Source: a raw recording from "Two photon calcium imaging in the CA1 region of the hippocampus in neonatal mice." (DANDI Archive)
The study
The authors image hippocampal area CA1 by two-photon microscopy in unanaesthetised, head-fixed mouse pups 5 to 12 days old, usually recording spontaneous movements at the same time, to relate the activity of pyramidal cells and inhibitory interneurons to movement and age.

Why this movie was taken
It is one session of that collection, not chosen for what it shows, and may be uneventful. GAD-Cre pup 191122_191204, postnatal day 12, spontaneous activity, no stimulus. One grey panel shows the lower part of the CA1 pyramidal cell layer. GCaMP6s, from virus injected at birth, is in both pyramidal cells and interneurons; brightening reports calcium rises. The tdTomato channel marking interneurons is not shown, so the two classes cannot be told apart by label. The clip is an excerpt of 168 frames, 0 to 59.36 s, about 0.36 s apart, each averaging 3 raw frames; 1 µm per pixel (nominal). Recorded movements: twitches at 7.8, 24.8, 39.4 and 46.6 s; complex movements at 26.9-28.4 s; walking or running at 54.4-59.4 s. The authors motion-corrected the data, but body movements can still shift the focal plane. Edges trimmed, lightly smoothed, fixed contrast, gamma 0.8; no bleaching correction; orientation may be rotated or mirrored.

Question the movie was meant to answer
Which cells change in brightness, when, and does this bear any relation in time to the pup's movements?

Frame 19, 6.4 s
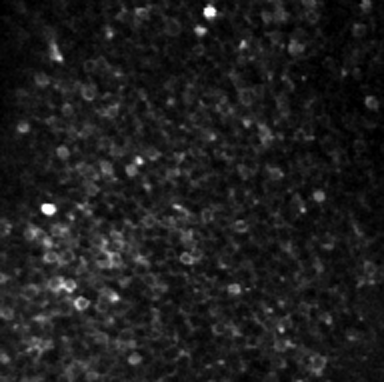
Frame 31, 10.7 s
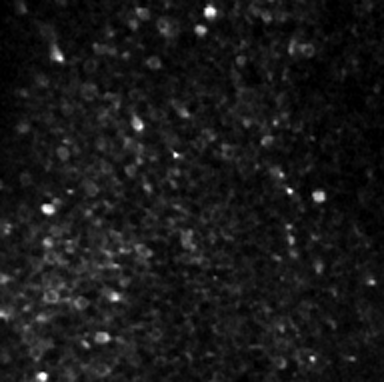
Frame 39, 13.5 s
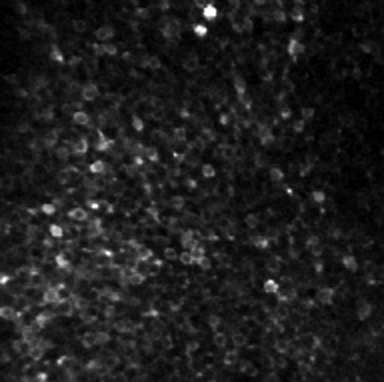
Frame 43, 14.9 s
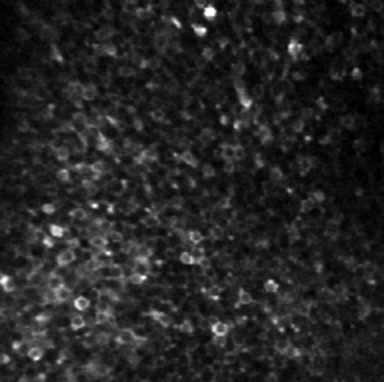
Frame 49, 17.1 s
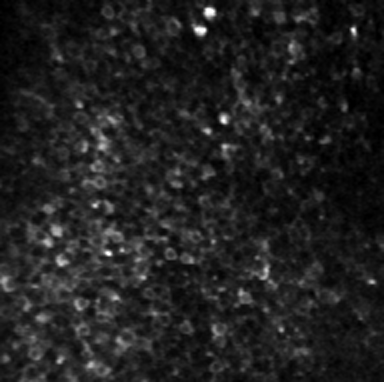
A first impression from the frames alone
CA1 recruitment builds for seconds before each twitch and the run, and crests close to them. Frames: rings and neuropil start to brighten 2-4 s before the twitches at 7.8, 24.8, 39.4 and 46.6 s and the run at 54.4 s, and crest within 0.8 s of each. Feedback from the recorded movements therefore cannot start these rises. Inference: a shared arousal or brainstem fluctuation may drive both, or movements may be released preferentially at the peak of an internal CA1 cycle. The strongest crest (15.3 s) had no recorded movement and the complex movement (26.9-28.4 s) fell in a lull, so the relation is loose. Five events are few, and the notes put chance at about 1 in 25.

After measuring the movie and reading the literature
Hippocampal activity builds before pups' brief movements
In short recordings from two 12-day-old mouse pups, all 8 brief movements (twitches and startles) came within 0.8 seconds of a crest in hippocampal CA1 activity, whereas only 2 of 8 longer movements at that age did; the source paper already reports that activity builds about one second before movement.

The cause of this pattern is untested: there is no EMG, sleep staging or manipulation. What can be tested is timing.

In this P12 pup, CA1 fluorescence swells and subsides, with a median 7.7 s between crests. Five of six recorded movements, all four twitches and the run, fall within 0.8 s of a crest, as they do at only 4 of 594 circular shifts. The complex movement falls on a decline, and the largest of the six crests has no recorded movement. Rises are visible 2.1-3.6 s beforehand; the 39.4 s rise is weak and local. So the observation holds, except that "whole sheet" does not describe that event.

The rises look neural. About 70% of 404 ROIs brighten at the large crests, rings resolve, and lateral shift stays below 0.3 px. Averaging three frames blurs timing by a fraction of a second and cannot make a 2 s rise. The excerpt was anchored on movement and is about 4% of the session, so its counts may not represent the whole.

Over the three P12 clips in which it appears, 8 of 8 brief movements lie at crests, seven of them from one pup. Across all four P12 clips only 2 of 8 long movements do, near chance. This narrows the claim to brief movements, though the split was examined afterwards and the paper found no significant difference between types. In the two replicate clips alone, ROI recruitment is 1.49 times its mean in the 2 s before movement (p=0.008), but not 4 to 2 s before (p=0.15). The dependable lead is therefore 1-2 s. P7 twitches are at chance (3 of 11) and P6 shows 0 of 4, though the ROI measure also missed the expected P7 response.

Several results cut the other way. Recruitment peaked after movement in 3 of 8 brief events. Activity before exceeded activity after in only 4 of 8 replicate movements. The fall in replicate ROI rate is p=0.064, although mean fluorescence falls clearly (p=0.001). Small unrecorded movements remain the strongest rival.

The source paper, which I opened, already says that activity builds about 1 s before movement in P12 pups and suggests arousal or neuromodulation. It also reports the fall afterwards. Bursting every 2-10 s at about P11 is known (PMC9762703). What is left is the single-event view, and the question whether the fall is partly a burst ending by itself. Ten crests with movement and six without decayed alike (24% and 19% left after 3 s, p=0.56), but this is far too few to settle it. It is a real but modest illustration of a published result.

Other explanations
1. Feedback from earlier, unrecorded small movements (about 25%, untested). For: no EMG; authors concede undetected movements such as whisking. Against, weakly: no image jolt before the twitches, but image motion also misses some recorded twitches.

2. Chance alignment (about 10%). For: few movements, about 60 s per clip, 7 of 8 brief events from one pup, brief/long split examined after the fact. Against: replicate ROI test p=0.008; the paper's averages.

3. Late labels or synchronisation error (under 5%). Image jolts in other clips mostly follow labels by 0.1-0.7 s. In the main clip no twitch gives a clear timing check.

4. Focus, brightness or haemodynamic artefact (under 5%). Most ROIs brighten, local-background-subtracted ROIs agree, no lateral shift. Slow z-drift cannot be excluded in one plane.

5. Corollary discharge (under 5%): a lead of 1-2 s is too long, as the authors argue.

6. Processing or excerpting (under 5%). Three-frame averaging (0.36 s) and my smoothing blur timing by roughly half a second and could not create a 2 s rise. Most clips start 7.8 s before a movement, which selects on movement, not on crests; but each excerpt is about 4% of the 12,500-frame session, so counts may not represent it. A single optical plane means no depth projection.

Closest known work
Nearest: PMC9363116 (opened), same dataset, age and phenomenon, with the same candidate explanation. Left over: individual rises visible by about 2 s, brief movements sitting on crests of a 6-9 s wave (8 of 8), and movement-free crests decaying alike. This session may be among those averaged, so it is not independent confirmation.

PMC9762703 (opened): CA1 at about P11 alternates between silence and bursts, inter-burst period about 2-10 s. Matches the waves; mostly under nitrous oxide, and no alignment to movement onset in the passages read.

PMC6458146 (opened): adult mice, hippocampal LFP amplitude drops about 4 s before micro-arousal motor bursts. Also seconds before movement, but a drop, in adult slow-wave sleep.

PMC10217913 (abstract only): movement feedback triggers early sharp waves in neonatal rats, the opposite order.

PMC6281370 (abstract only): corollary discharge peaks sharply at twitch onset in week-old rats, a much shorter timescale.

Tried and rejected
Lateral motion, late labels and repeated frames as causes: not supported. A whole-sheet rise at all five events: rejected for 39.4 s. A rule for all movement types: rejected, 2 of 8 long movements at crests. Recruitment peaking before most movements in every clip: withdrawn, only 1 of 3 brief events in 15974719. The same effect at P6-P7: not found; but the ROI measure also missed the post-twitch increase expected at P7, so this absence is weak evidence. At P6 mean fluorescence does rise after movement (p=0.011 at +1 s).

